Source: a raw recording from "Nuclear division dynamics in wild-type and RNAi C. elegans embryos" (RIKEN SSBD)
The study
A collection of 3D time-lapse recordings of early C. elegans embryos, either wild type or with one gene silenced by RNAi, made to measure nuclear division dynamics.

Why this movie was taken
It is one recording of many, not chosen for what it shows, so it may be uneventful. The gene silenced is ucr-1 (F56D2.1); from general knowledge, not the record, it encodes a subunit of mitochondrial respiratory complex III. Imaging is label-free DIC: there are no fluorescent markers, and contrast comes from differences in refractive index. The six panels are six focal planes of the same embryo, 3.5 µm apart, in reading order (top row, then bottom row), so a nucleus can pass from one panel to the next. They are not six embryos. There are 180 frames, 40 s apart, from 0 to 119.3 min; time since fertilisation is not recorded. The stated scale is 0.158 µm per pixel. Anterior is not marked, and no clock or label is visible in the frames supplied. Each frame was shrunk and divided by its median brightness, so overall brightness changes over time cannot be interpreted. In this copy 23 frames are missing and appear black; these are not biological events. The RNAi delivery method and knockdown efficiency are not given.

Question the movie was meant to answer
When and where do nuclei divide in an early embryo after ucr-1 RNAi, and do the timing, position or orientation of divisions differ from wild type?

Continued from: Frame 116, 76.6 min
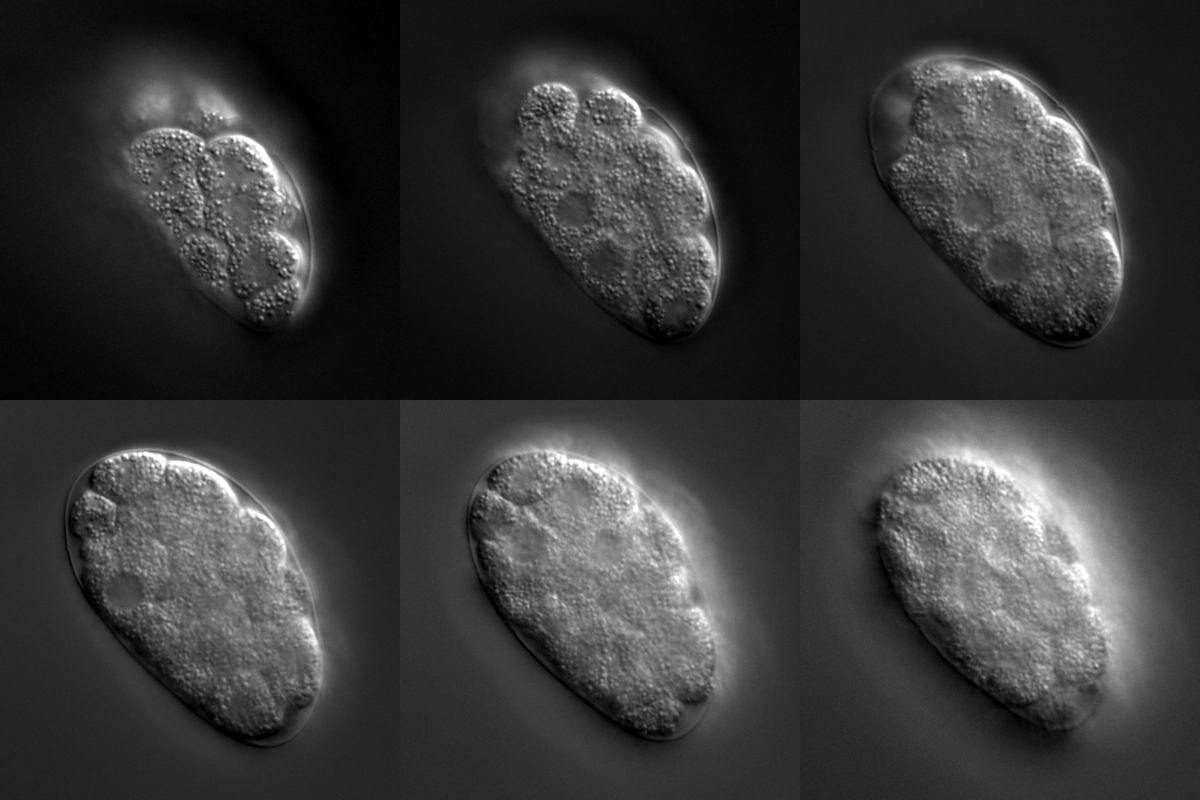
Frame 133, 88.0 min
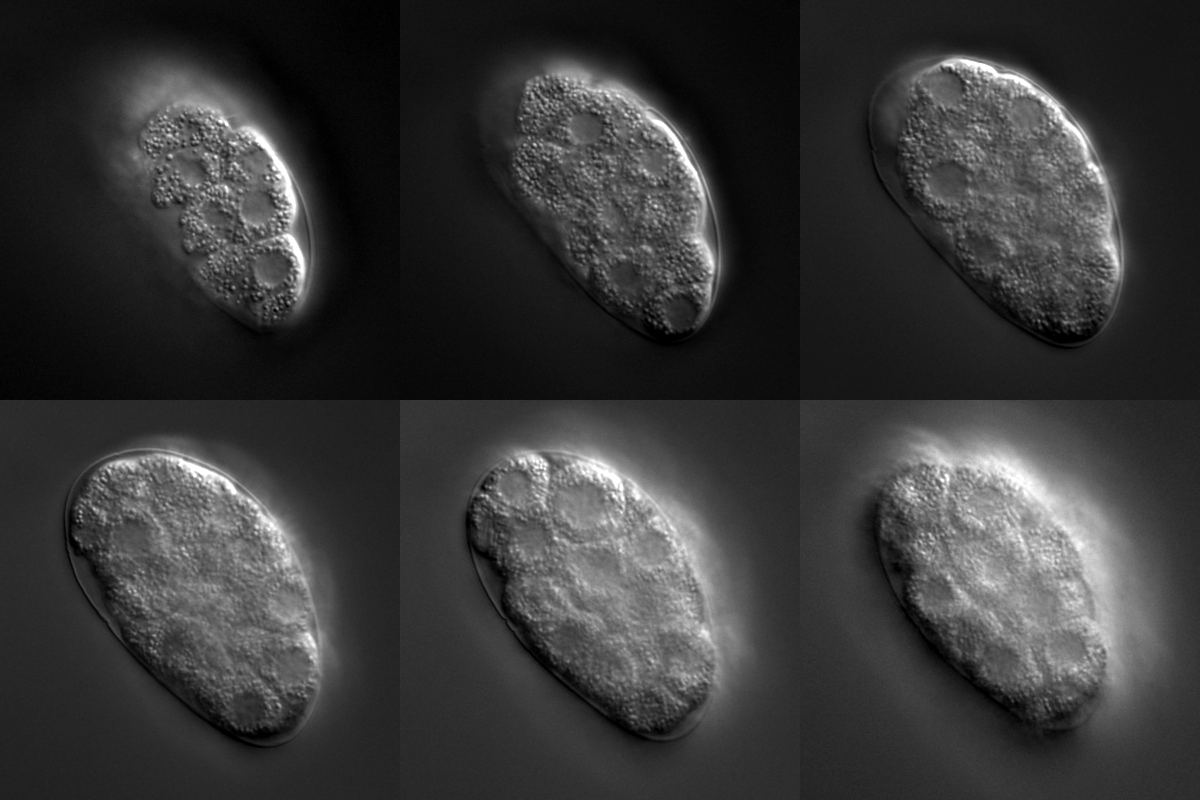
The AB lineage settles into interphase after its fourth division round, the MS daughters follow into mitosis, and E's daughters begin to move inward. In the upper AB cells, irregular granule-poor zones become round nuclei by about 80–82 min, and the scalloped dorsal flank smooths, probably as nuclear envelopes reform and cortical tension falls. At the anterior tip two nuclei replace one by 80.6 min.

The MS daughters' nuclei sharpen by 80.6 min, then enlarge and blur from about 83–84 min and are gone by 86.7 min. Notches cut the ventral flank and small nuclei lie nearby at 88.0 min, probably their daughters. This comes about 23 min after MS divided, close to the 22–24 min wild-type MS cycle (PMC4152275), and brings the embryo to about 26 cells.

E's daughters stay in interphase. Ea's nucleus moves about 4 µm away from the ventral surface between 76.6 and 88.0 min, Ep's only 1–2 µm, and a gap opens over them on the ventral flank. This fits the start of gastrulation, when Ea and Ep internalize ventrally at the 26-cell stage (PMC3583717), although membranes are too indistinct to show apical constriction. The C daughters and D keep large nuclei at the posterior end. Cycles continue despite ucr-1 RNAi.

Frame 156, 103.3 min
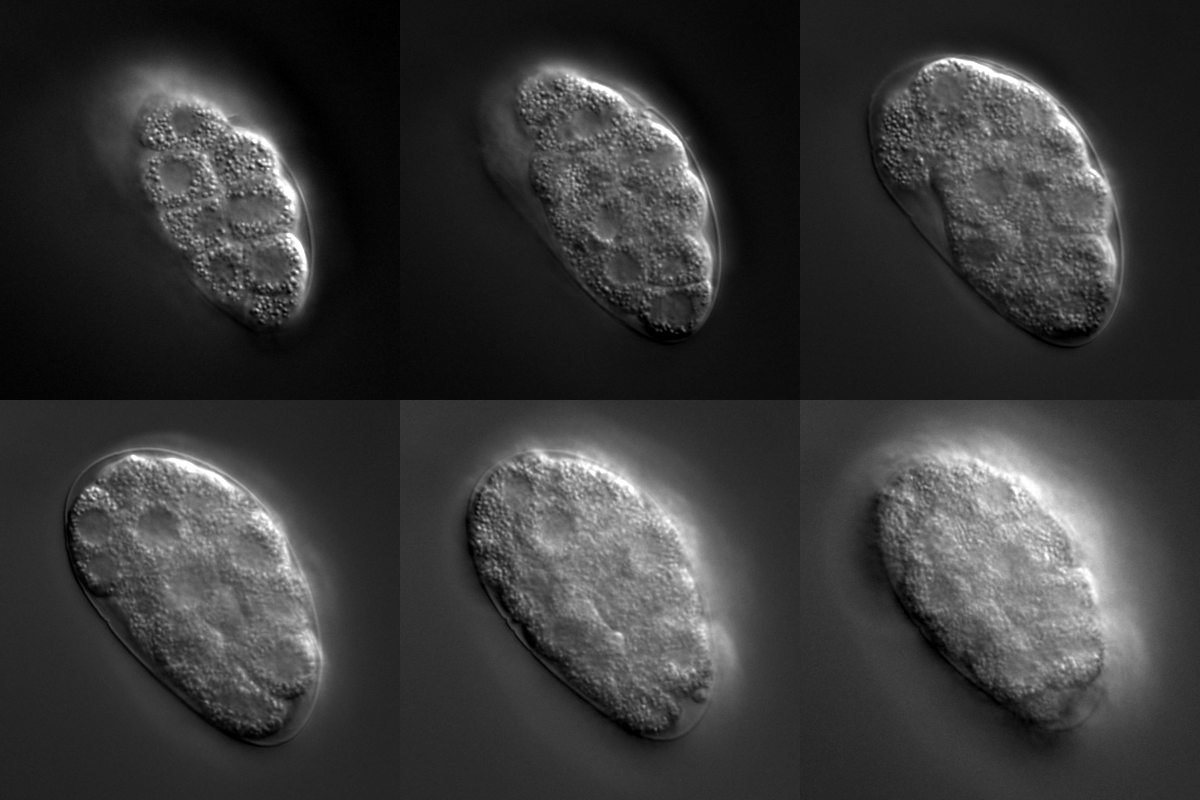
Gastrulation proceeds: E's daughters sink into the embryo while most AB cells remain in a long interphase. Ea's nucleus moves about 5 µm further from the ventral surface, mostly between 88 and 97 min, and Ep's about 4 µm, ending with both beneath a ventral gap. Both nuclei stay crisp, about 40 min after E divided. This long interphase is normal: the E daughters' cycle lasts 40–42 min in wild type (PMC4152275). In wild type, contractile apical actomyosin flows accompany internalization and neighbours close over the cells (PMC3583717). Here posterior cells, presumably P4 and D, spread along the flank over the edge of the gap, fitting that closure, though a gap remains at 103.3 min.

A large C daughter nucleus deep at the posterior end is crisp until 90.6 min and gone by 92.7 min, about 25 min after C divided, and its neighbourhood is then reshaped as the cell probably cleaves. The ragged ventral flank smooths by 93.3 min and round nuclei stand out there, probably in rebuilt MS descendants.

Upper AB nuclei are still distinct at 102 min; by 103.3 min some are broader and softer-edged as the dorsal flank scallops, so the fifth AB round is starting. Repeated cycling and ingression argue against a strong ucr-1 RNAi arrest.

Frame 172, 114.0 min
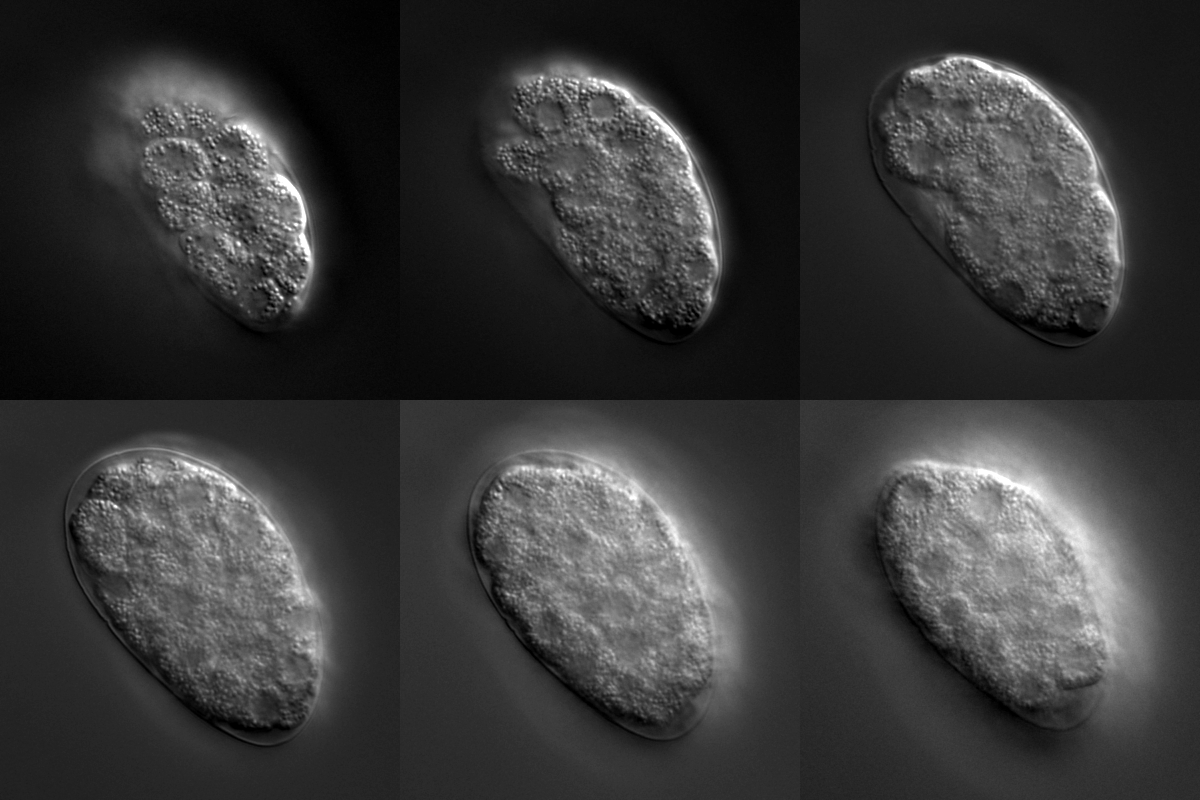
The AB cells go through their fifth round of mitosis and cytokinesis, and the slower lineages follow. Upper AB nuclei disappear between about 103 and 105 min. The dorsal flank is deeply cleft by 105.3 min and breaks into smaller lobes by 106.6 min, supporting the earlier late-prophase reading. Small round nuclei appear in the second plane by 108.6 min, so nuclear envelopes are probably reforming. This round gives 32 AB cells in wild type, though they cannot be counted here. It comes about 29 min after the previous one, so the AB cycle has lengthened.

Inside the embryo, the two internalized E nuclei lose their outlines by about 107 min, roughly 44 min after E divided, so Ea and Ep are probably entering mitosis; cleavage is not resolved.

Round nuclei persist in several cells along the ventral flank through 110.6 min, then fade or broaden by 114.0 min in presumed MS descendants. The presumed D nucleus at the posterior end is lost by 114.0 min, about 40 min after P3 divided.

A granular posterior cell, presumably P4, protrudes over the ventral gap from 110.6 min. In wild type P4 and a D daughter are among the cells that extend over the internalized endoderm (PMC3583717), so this is probably part of gap closure. Lineage timing still shows no ucr-1 RNAi arrest.

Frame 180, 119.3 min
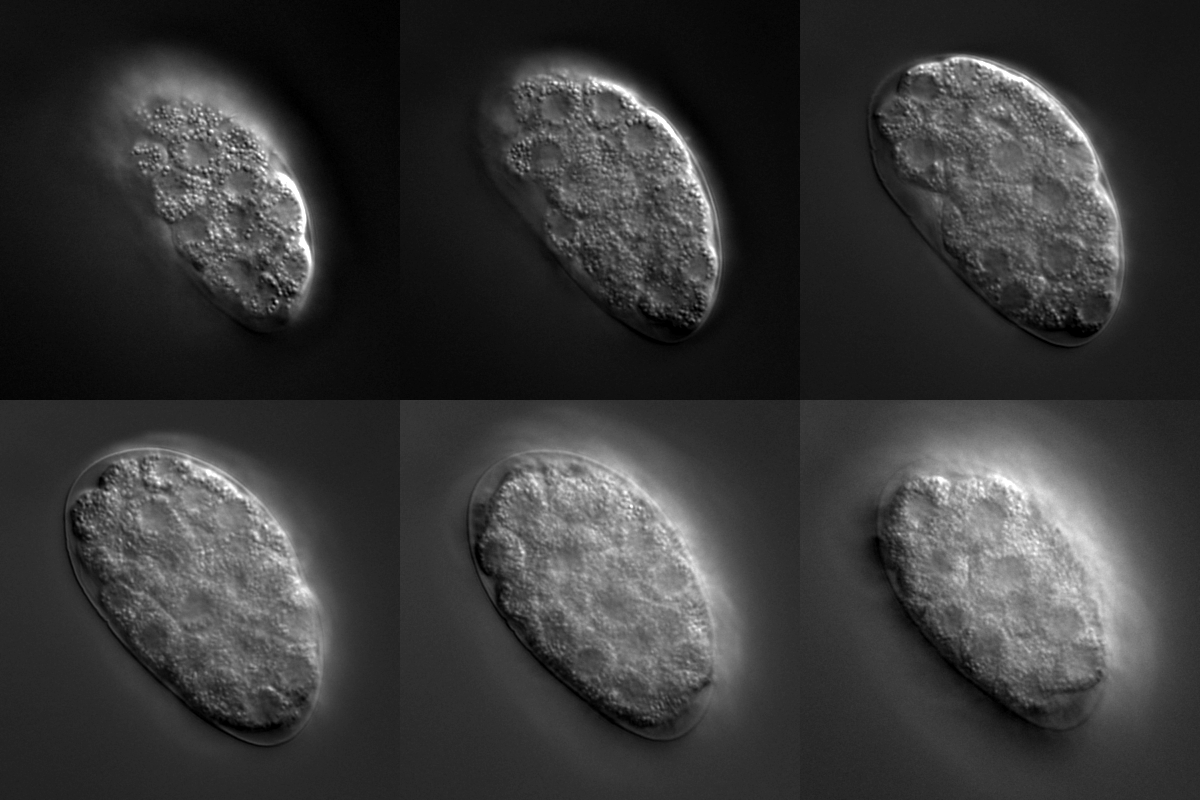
The embryo returns largely to interphase after its latest division wave. Smooth, granule-free areas emerge among the upper cells by 116.0–116.6 min, and by 119.3 min round nuclei stand out across several planes, most clearly in the third. Nuclear envelopes have probably reformed and import is enlarging the nuclei, although some may simply have moved into focus.

The granular posterior cell overhanging the ventral gap, presumably P4, now shows a sharp nucleus, so it is intact and in interphase while its neighbours divide, in line with the slow germline cycle. It stays at the surface, as a cell helping to cover the endoderm would, and the gap beneath it narrows without closing fully. Beside it, an uppermost cell, probably an MS descendant because it kept its nucleus through the AB wave, loses that outline by 114.6–116.0 min as a boundary sharpens next to it by 116.6 min. It has probably divided late, though displacement is possible.

Cycling, lineage asynchrony and internalization thus continue to the end, arguing against an early arrest after ucr-1 RNAi. Incomplete knockdown and maternal mitochondrial buffering could both explain this.

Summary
Maternal stores drive this embryo's rapid cleavages, while cortical polarity and spindle forces set where each cell divides and how large its daughters are. The pronuclei meet near the presumed posterior end (0.0 min) and move to the centre by 1.3 min. The zygote breaks down its nuclear envelopes between 3.3 and 6.7 min and cleaves at about 8 min. AB furrows by 22.7 min, about 2 min before P1, and eggshell confinement probably skews it into the rhomboid four-cell arrangement. ABa and ABp divide next (36–39 min), then EMS (42 min) and P2 (45–47 min), which gives a small P3 and a larger C.

Each lineage then keeps its own clock. AB divides in nearly synchronous waves at about 53–57, 74–77 and 103–106 min. MS and E cleave together at 62–64 min, C at about 67–68 min and P3 at about 74–76 min. The MS daughters follow at 84–87 min and a C daughter at about 92 min. E's daughters pause, sink inward from the ventral side between about 80 and 97 min as gastrulation begins, and lose their nuclear outlines only at about 107 min. Presumed D follows near 114 min. At 119.3 min many small interphase nuclei fill the embryo, without obvious embryo growth.

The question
The movie shows when and roughly where the early divisions occur: zygote at 8.0 min, AB at 22.7, P1 at 24.7, ABa/ABp at 36–39, EMS at 42–43.3, P2 at 45.3–47.3, MS and E at 62–64, C at 67–68 and P3 at 74–76. Their order, orientations and unequal P-lineage cleavages look like wild type, and repeated cycling rules out an early arrest.

Timing does differ from the available controls. From AB's division to the fourth AB round takes about 54 min here and 52–53 min in a second ucr-1 RNAi recording, against 44–47 min in four wild-type recordings, so both RNAi embryos run roughly 15–20% slower. The slowing looks like a general stretch rather than a delay at one step. It cannot be assigned to ucr-1, because there are only two RNAi embryos, the file names suggest recordings months apart from the controls, and temperature and knockdown are not given. After the 24-cell stage, missing frames and divisions along the viewing axis prevent a full lineage.

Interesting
1. The general slowing in both ucr-1 RNAi embryos. Weaker respiration could slow every cycle alike, but a cooler room would do the same. Confidence is good that the intervals differ and low in the cause. RNAi and control embryos filmed side by side at a controlled temperature would test it.

2. The E daughters keep a long cycle and internalize on schedule. About 44 min separate E's cleavage from the loss of its daughters' nuclear outlines, against a 40–42 min cycle in wild type (PMC4152275), and they move inward from about the 26-cell stage, as in wild type (PMC3583717). Confidence is fairly good for the movement and moderate for the division time. An endoderm reporter with a membrane marker would confirm it.

3. A ventral gap over the E cells is still open at 119.3 min, with a posterior cell, presumably P4, overhanging it. It may be normal closure in progress or closure that is slow. Confidence is low, because no control was scored for it. Scoring gap closure and hatching in RNAi and control embryos would decide.

